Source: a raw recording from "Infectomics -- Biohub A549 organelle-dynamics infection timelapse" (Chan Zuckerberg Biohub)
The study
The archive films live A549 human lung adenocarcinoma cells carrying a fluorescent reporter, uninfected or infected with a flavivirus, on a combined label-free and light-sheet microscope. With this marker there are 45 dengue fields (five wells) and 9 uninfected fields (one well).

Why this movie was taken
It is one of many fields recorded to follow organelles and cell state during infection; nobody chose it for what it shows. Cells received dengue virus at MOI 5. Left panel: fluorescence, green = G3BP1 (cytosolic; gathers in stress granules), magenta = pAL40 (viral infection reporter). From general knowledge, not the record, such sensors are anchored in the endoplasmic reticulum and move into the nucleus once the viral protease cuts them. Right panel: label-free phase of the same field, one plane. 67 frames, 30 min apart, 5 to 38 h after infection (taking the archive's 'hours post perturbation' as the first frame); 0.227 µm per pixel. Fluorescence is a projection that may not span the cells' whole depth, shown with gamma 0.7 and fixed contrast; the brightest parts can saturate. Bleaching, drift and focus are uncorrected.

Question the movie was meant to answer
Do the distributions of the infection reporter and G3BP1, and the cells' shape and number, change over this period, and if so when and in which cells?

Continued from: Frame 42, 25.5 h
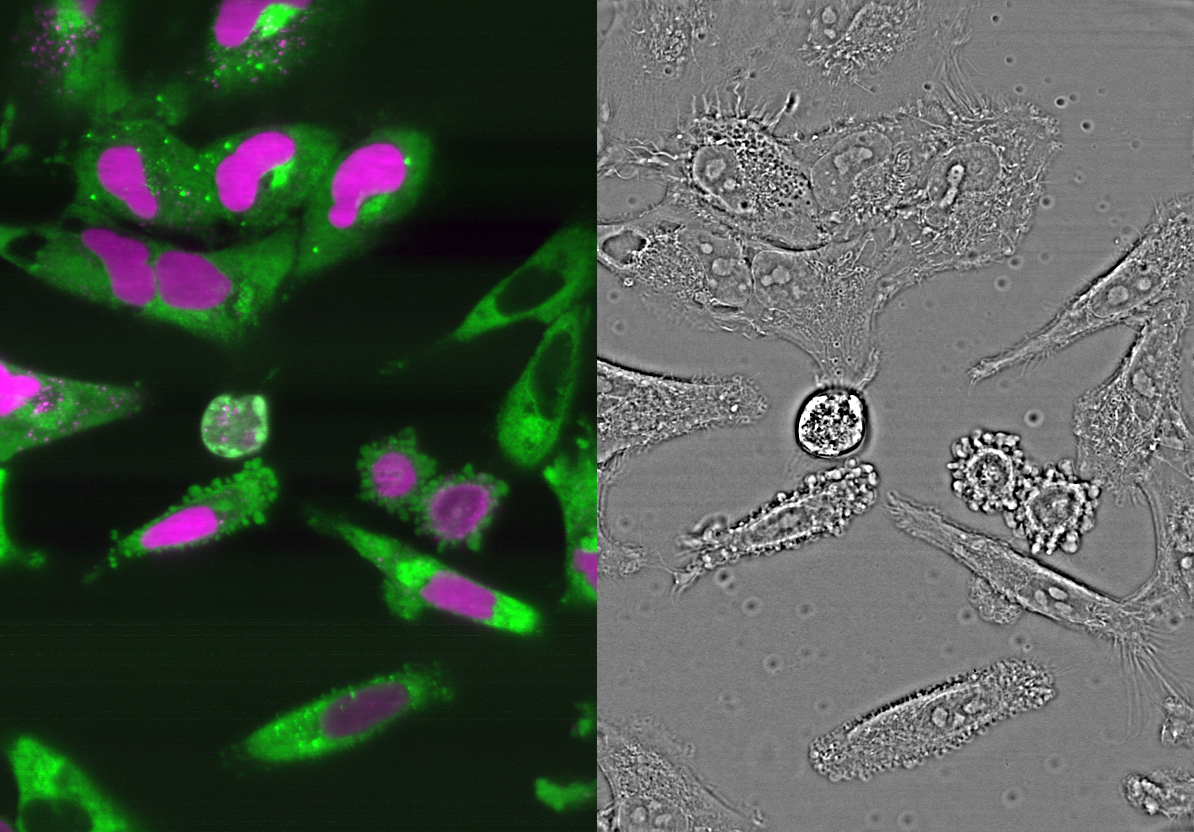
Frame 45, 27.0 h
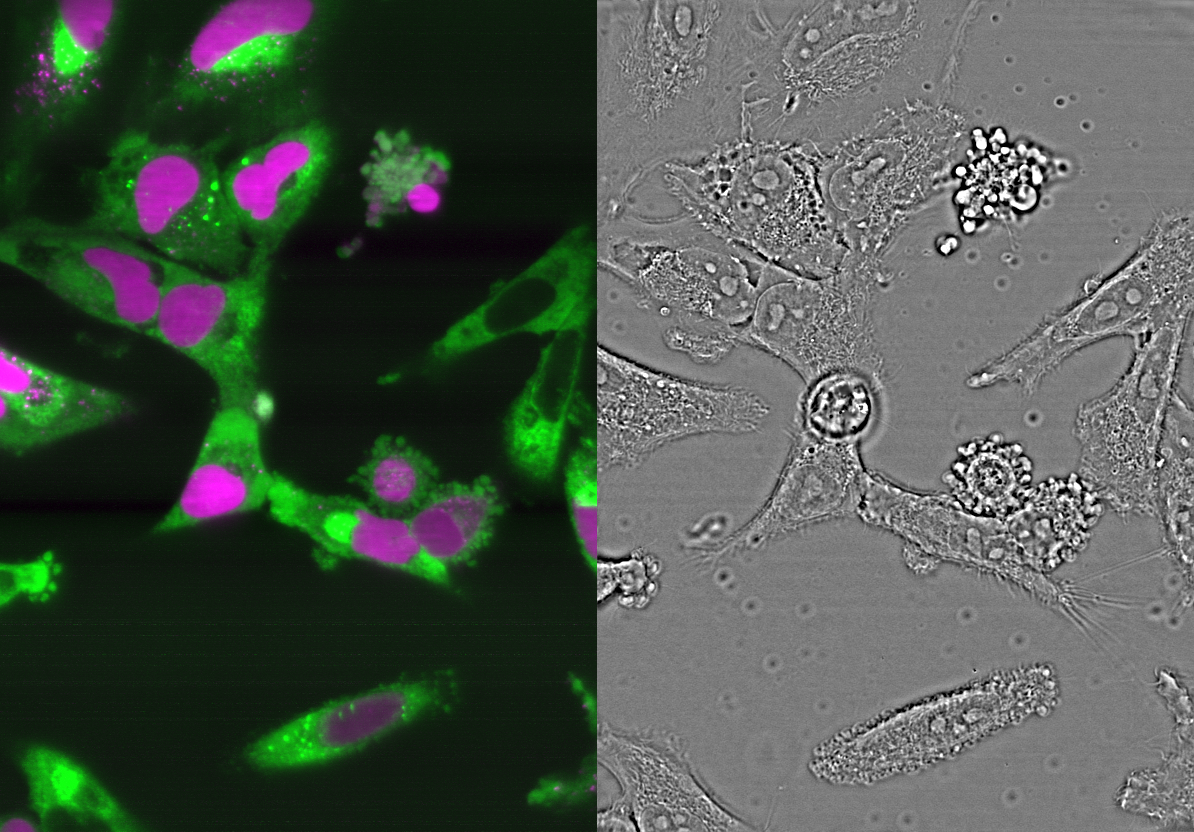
A second cluster cell dies, and the earlier sphere probably ruptures. The upper-right cell is still flat at 26 h, with G3BP1 filling its nuclear hollow; by 26.5 h it has collapsed into blebs around a condensed, strongly pAL40-positive nucleus. By 27 h it is a detached-looking cluster of blebs with a compact pAL40 ball, and both markers mix in the blebs. This fits apoptosis with nuclear condensation, and shows that nuclear pAL40 and a G3BP1 patch can precede death, without proving infection caused it.

The sphere keeps its G3BP1 until 26.5 h, then loses nearly all of it by 27 h while its clearer outline remains in phase. Membrane failure after apoptosis fits best and argues against mitosis, though lifting beyond the imaged depth is possible.

The spindle-shaped cell instead stops blebbing, respreads and contacts the cluster and the elongated reporter cell. That cell's G3BP1 patch, beside its nucleus since about 23 h, compacts into a dense mass by 26 h. A pAL40-poor cell at the lower edge also builds a dense perinuclear G3BP1 mass by 26.5 h, so this assembly does not need the reporter. The upper-middle clump disperses by 26.5 h, while the upper-left cell's bodies persist.

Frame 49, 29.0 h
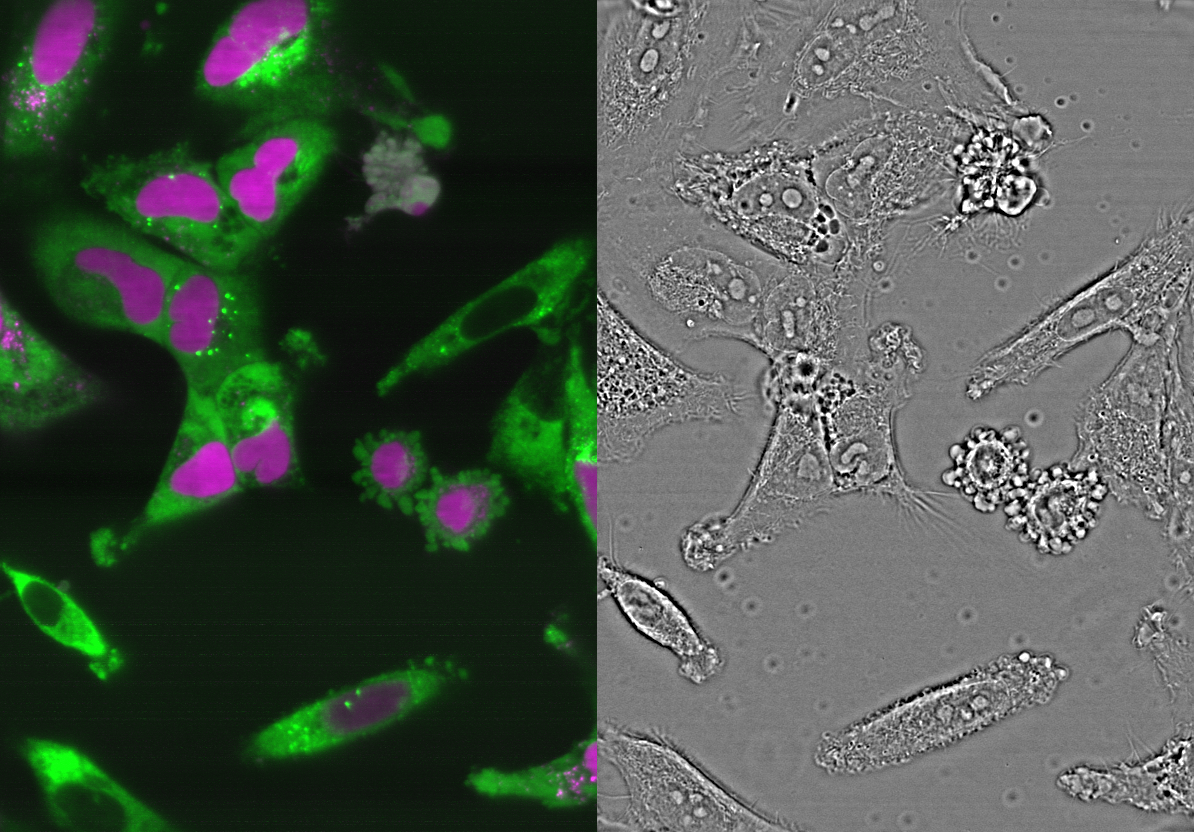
The cluster's stress response restarts in one cell while the dead cells degrade. In the lower pair, the right-hand cell converts its diffuse G3BP1 patch into many small bodies by 28 h. By 29 h these are fewer and lie closer to a newly notched nucleus, which fits granule fusion or partial dissolution. The paired cell forms none, so the trigger acts cell by cell. The upper-left cell's bodies thin out.

The elongated reporter cell peels away from the blebbing pair and shortens against the spindle-shaped cell by 28.5 h. Its nucleus folds while the G3BP1 mass stays beside it, and by 29 h its cytoplasm looks vacuolated.

The upper-right corpse holds its compact pAL40 ball until 28 h, then loses most of it by 29 h as G3BP1 fades, probably through secondary necrosis. The ruptured sphere loses its smooth outline against the cluster.

The blebbing pair now has filled pAL40 centres, so the hollows were not terminal. A pAL40-poor cell enters rounded, then respreads into a spindle, showing that unreporting cells stay motile.

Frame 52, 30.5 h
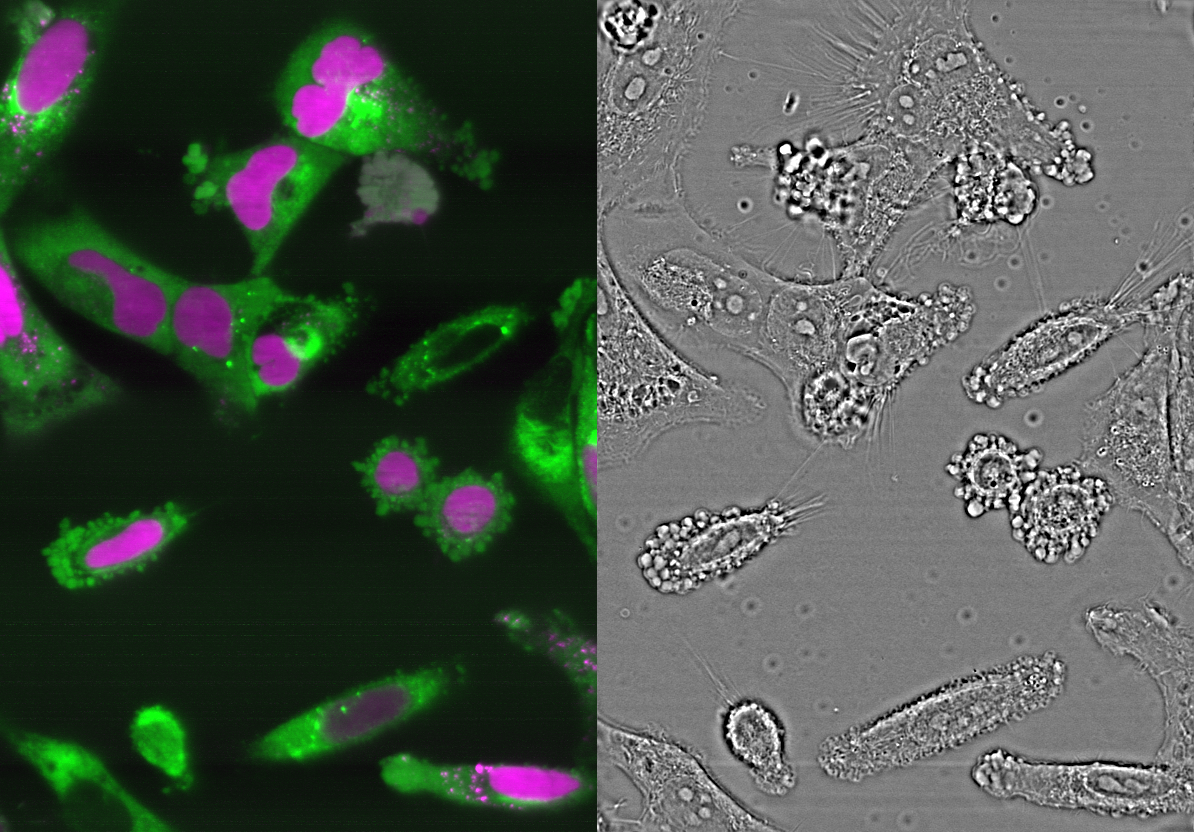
A third cluster cell dies, this time after extensive vacuolation. The upper-left cell, already vesicular at 25.5 h, develops larger vacuoles by 29.5 h. At 30 h they crowd its cytoplasm, but it is still spread, with an intact pAL40-bright nucleus and a G3BP1 patch beside it. By 30.5 h it is a refractile mass of blebs with almost no pAL40 in view and only a few G3BP1-containing blebs at its edge. It may have lost its contents early or rounded up beyond the imaged depth; one frame cannot separate these. Paraptosis-like death with ER-derived vacuoles is described for Zika virus (PMC6971992); whether dengue drives it here is a guess.

The elongated reporter cell has similar vacuoles beside its folded nucleus and G3BP1 mass, so it may be at risk. The spindle-shaped cell pulls free, its tether gone by 30.5 h, and blebs again while retaining nuclear pAL40.

In the lower pair, the notched nucleus becomes oval as granules dwindle. A pAL40-poor spindle cell contracts and shows more G3BP1 bodies, so these do not require reporter signal.

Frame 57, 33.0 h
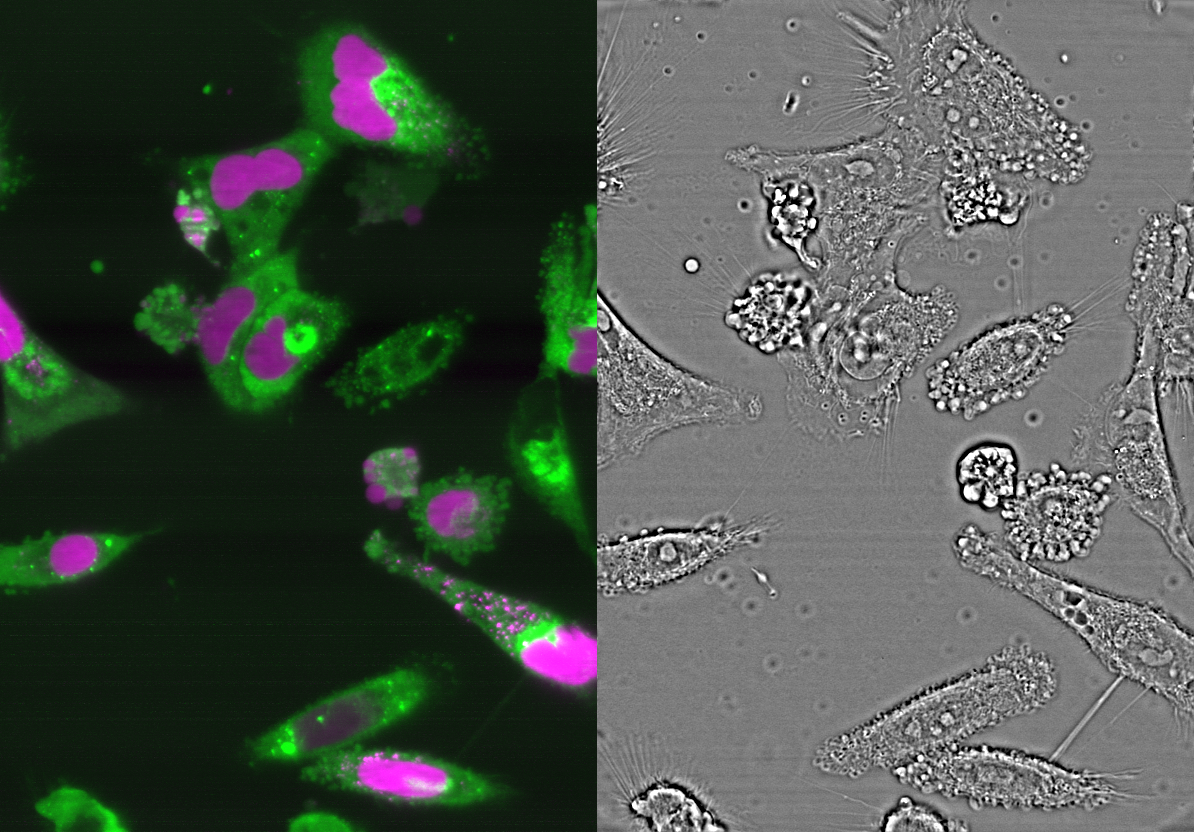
Two more reporter cells die, by visibly different routes. In the lower pair, the left cell stays flat through 32 h without forming G3BP1 granules. By 32.5 h it is narrow, with retraction fibres and a squeezed nucleus, and by 33 h only a blebbing G3BP1 mass remains, with little pAL40. Granules are therefore not a required prelude to death; early leakage or lifting beyond the imaged depth could explain the lost signal. In the blebbing pair, one cell's nucleus breaks up by 32 h, leaving compact pAL40 balls around mixed cytoplasm by 33 h, a classic apoptotic pattern. Its partner persists.

The upper-left corpse shows pAL40 balls again from 31 h, so it kept nuclear remnants and had only moved out of the imaged depth. At the lower edge, the pAL40-poor cell contracts abruptly by 32.5 h and its dense G3BP1 mass disperses into the cytoplasm.

The vacuolated elongated cell survives: its vacuoles become less obvious and it respreads after blebbing at 32.5 h, while its G3BP1 mass persists as a ring. The upper-middle cell scatters small G3BP1 bodies at 31.5 h, fewer by 33 h, suggesting another brief stress response. The spindle-shaped cell again stops blebbing and elongates.

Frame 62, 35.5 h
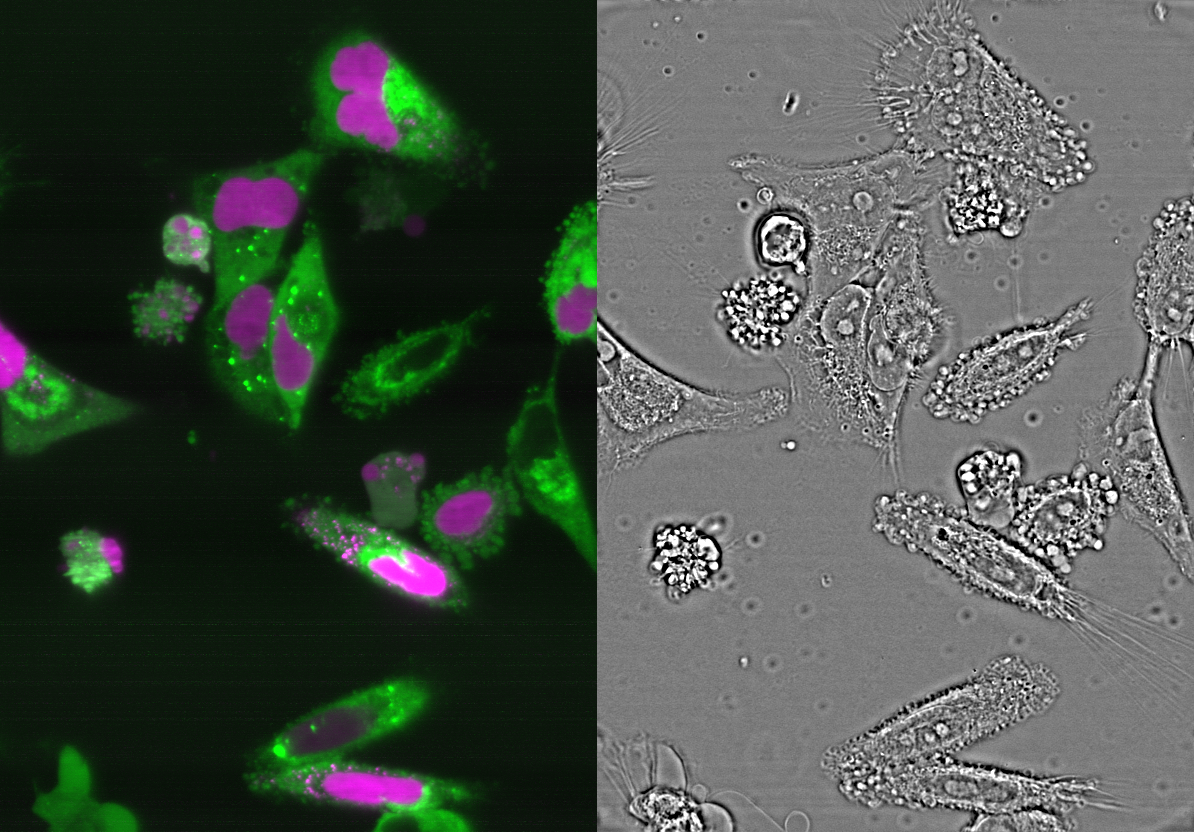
The spindle-shaped reporter cell dies after hours of blebbing and recovery, while a long-lived G3BP1 mass dissolves in a cell that survives. The spindle-shaped cell is still spread at 33.5 h and blebs by 34 h with its pAL40-filled nucleus intact, as in its earlier reversible episodes since 24.5 h. By 34.5 h it is a detached-looking cluster of blebs with pAL40 packed into compact bodies and G3BP1 retained, so apoptosis fits best and recovery from blebbing only postponed it. At the lower edge, the contracted pAL40-poor cell swells into large, smooth, G3BP1-filled balloons by 35.5 h. This suggests membrane-cortex detachment or early necrotic swelling, though not yet rupture.

In the cluster, the G3BP1 ring, part of a mass compact since 26 h, fills in by 34.5 h and breaks up by 35 h, leaving a faint patch. Small bodies then appear there and in the neighbouring lower-pair cell, where they are fewer and larger by 35.5 h. The ring was therefore reversible, which argues against an irreversible aggregate; a shared trigger is possible.

The brightest pAL40 cell loses its tether to the pair of elongated cells below it and shortens, still attached by retraction fibres.

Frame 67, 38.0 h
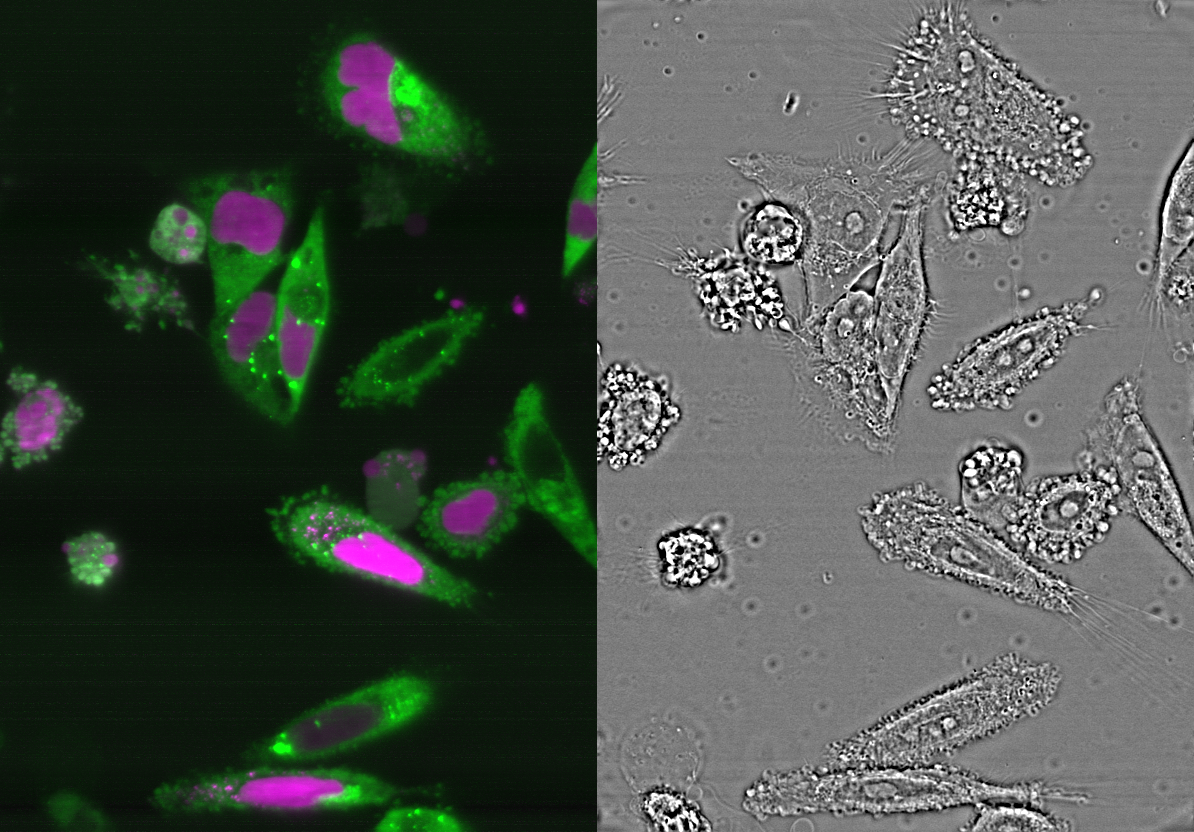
Two more cells are lost by different routes as the movie ends. The lower-edge cell's balloons keep their G3BP1 at 36 h, lose most of it by 36.5 h and remain as faint outlines by 37 h. Membrane permeabilisation best explains this, so the swelling was probably necrotic. The left-edge cell is still spread with a pAL40-bright nucleus at 36.5 h, but by 37 h it has apparently collapsed into a blebbing body. Its pAL40 looks clumped at 37.5 h and central at 38 h while its blebs retain G3BP1. Early apoptosis fits, though blebbing has reversed here before.

The lower cluster cells keep small G3BP1 bodies as gaps open between them, so this stress response outlasts some earlier ones. The blebbing oval pAL40-poor cell also gains G3BP1 bodies, so condensation again does not track the reporter.

Surviving reporter cells hold pAL40 at several times the cytoplasmic level in their nuclei, whereas uninfected nuclei in this experiment end at or below parity, so these cells were probably infected. The elongated cell's nucleus has faded but is still brighter than its cytoplasm, perhaps through bleaching or dilution. pAL40-poor cells remain unassignable, and the cause of each death is not reported.

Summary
Dengue needs ER translation and its own protease to replicate. pAL40 probably reports that protease by entering the nucleus, while G3BP1 condenses when translation stalls. At 5 h most cells are spread, with G3BP1 diffuse and pAL40 in puncta, haze and a nuclear rim. The elongated cell's nucleus starts to fill at about 8 h and most reporter nuclei in the cluster follow from 10 to 12 h, reaching about five times the nearby cytoplasm by 15 h. Divisions continue to about 23 h, and daughter nuclei refill rapidly with what is probably already cut reporter. G3BP1 bodies form clearly by 14.5 h. One cell completes a granule cycle between 16.5 and 19 h; from 20 h, other cells form scattered bodies or longer-lived perinuclear clumps, out of step with each other. Deaths begin around 22.5 h with the long-nucleus cell and continue at 26.5, 30.5, 32–33, 34.5 and probably 37 h. Most involve blebbing and nuclear condensation, but one cell is heavily vacuolated first and another balloons and loses G3BP1 at 36.5 h. By 38 h survivors stand among corpses, many contracted or blebbing.

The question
Yes for the reporter. Median nuclear-to-cytoplasmic pAL40 is about 1 until 9.5 h, above 3 by 11–11.5 h and roughly 4–13 later, in undivided cells as well as daughters. It stays near 0.6–1.1 in two uninfected fields (one well) and rises on a similar or slightly later schedule in a second dengue well. Infection with active protease is therefore likely in the cells that shift, including the lower elongated cell, which shifts first and then fades. Cells with almost no reporter cannot be judged. G3BP1 goes from diffuse to condensed in some cells after 14.5 h, mostly after 24 h, including pAL40-poor ones; late condensed bodies also increase in the other dengue field but not in the uninfected ones. Cells contract, bleb and die after 22.5 h, while uninfected fields show no comparable rise in rounded, refractile cells. Divisions, migration and deaths alter cell number, so the field gives no net count, and nothing here reports the cause of any one death. Loss of pAL40 puncta and lobed nuclei are not infection signs, since both occur without virus.

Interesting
1. Cleavage signal and cell division coexist: cells whose nuclei already hold pAL40 enter mitosis and daughters refill within an hour (12.5–13.5 and 17–18 h), whereas uninfected daughters stay near parity. I am confident of the contrast, less so that the pool was cut before mitosis. A cleavage-site mutant sensor and a protease inhibitor would test it.

2. G3BP1 condensates dissolve after very different lifetimes: about 2.5 h in one cell, but about 9 h for a dense mass compact from 26 h, on a patch visible since about 23 h. A pAL40-poor cell's mass, built by 26.5 h, disperses at 32.5 h as that cell contracts before its death. Transient granules probably reflect stress; the masses may be a different assembly. I am confident of reversibility, not of mechanism. Tests include FRAP, co-staining for eIF3, polyA RNA and NS3, cycloheximide, and PKR knockout.

3. Blebbing does not commit a cell to immediate death. The cell blebbing at 5 h probably divided at 12–12.5 h; one daughter died at 32–33 h while the other persists, still blebbing, to 38 h. The spindle-shaped cell blebbed and recovered repeatedly from 24.5 h before dying at 34.5 h. Survival is fairly certain, the lineage slightly less so. Weak adhesion or high contractility could explain it; caspase and membrane-integrity dyes with ROCK inhibition would separate these from slow death.

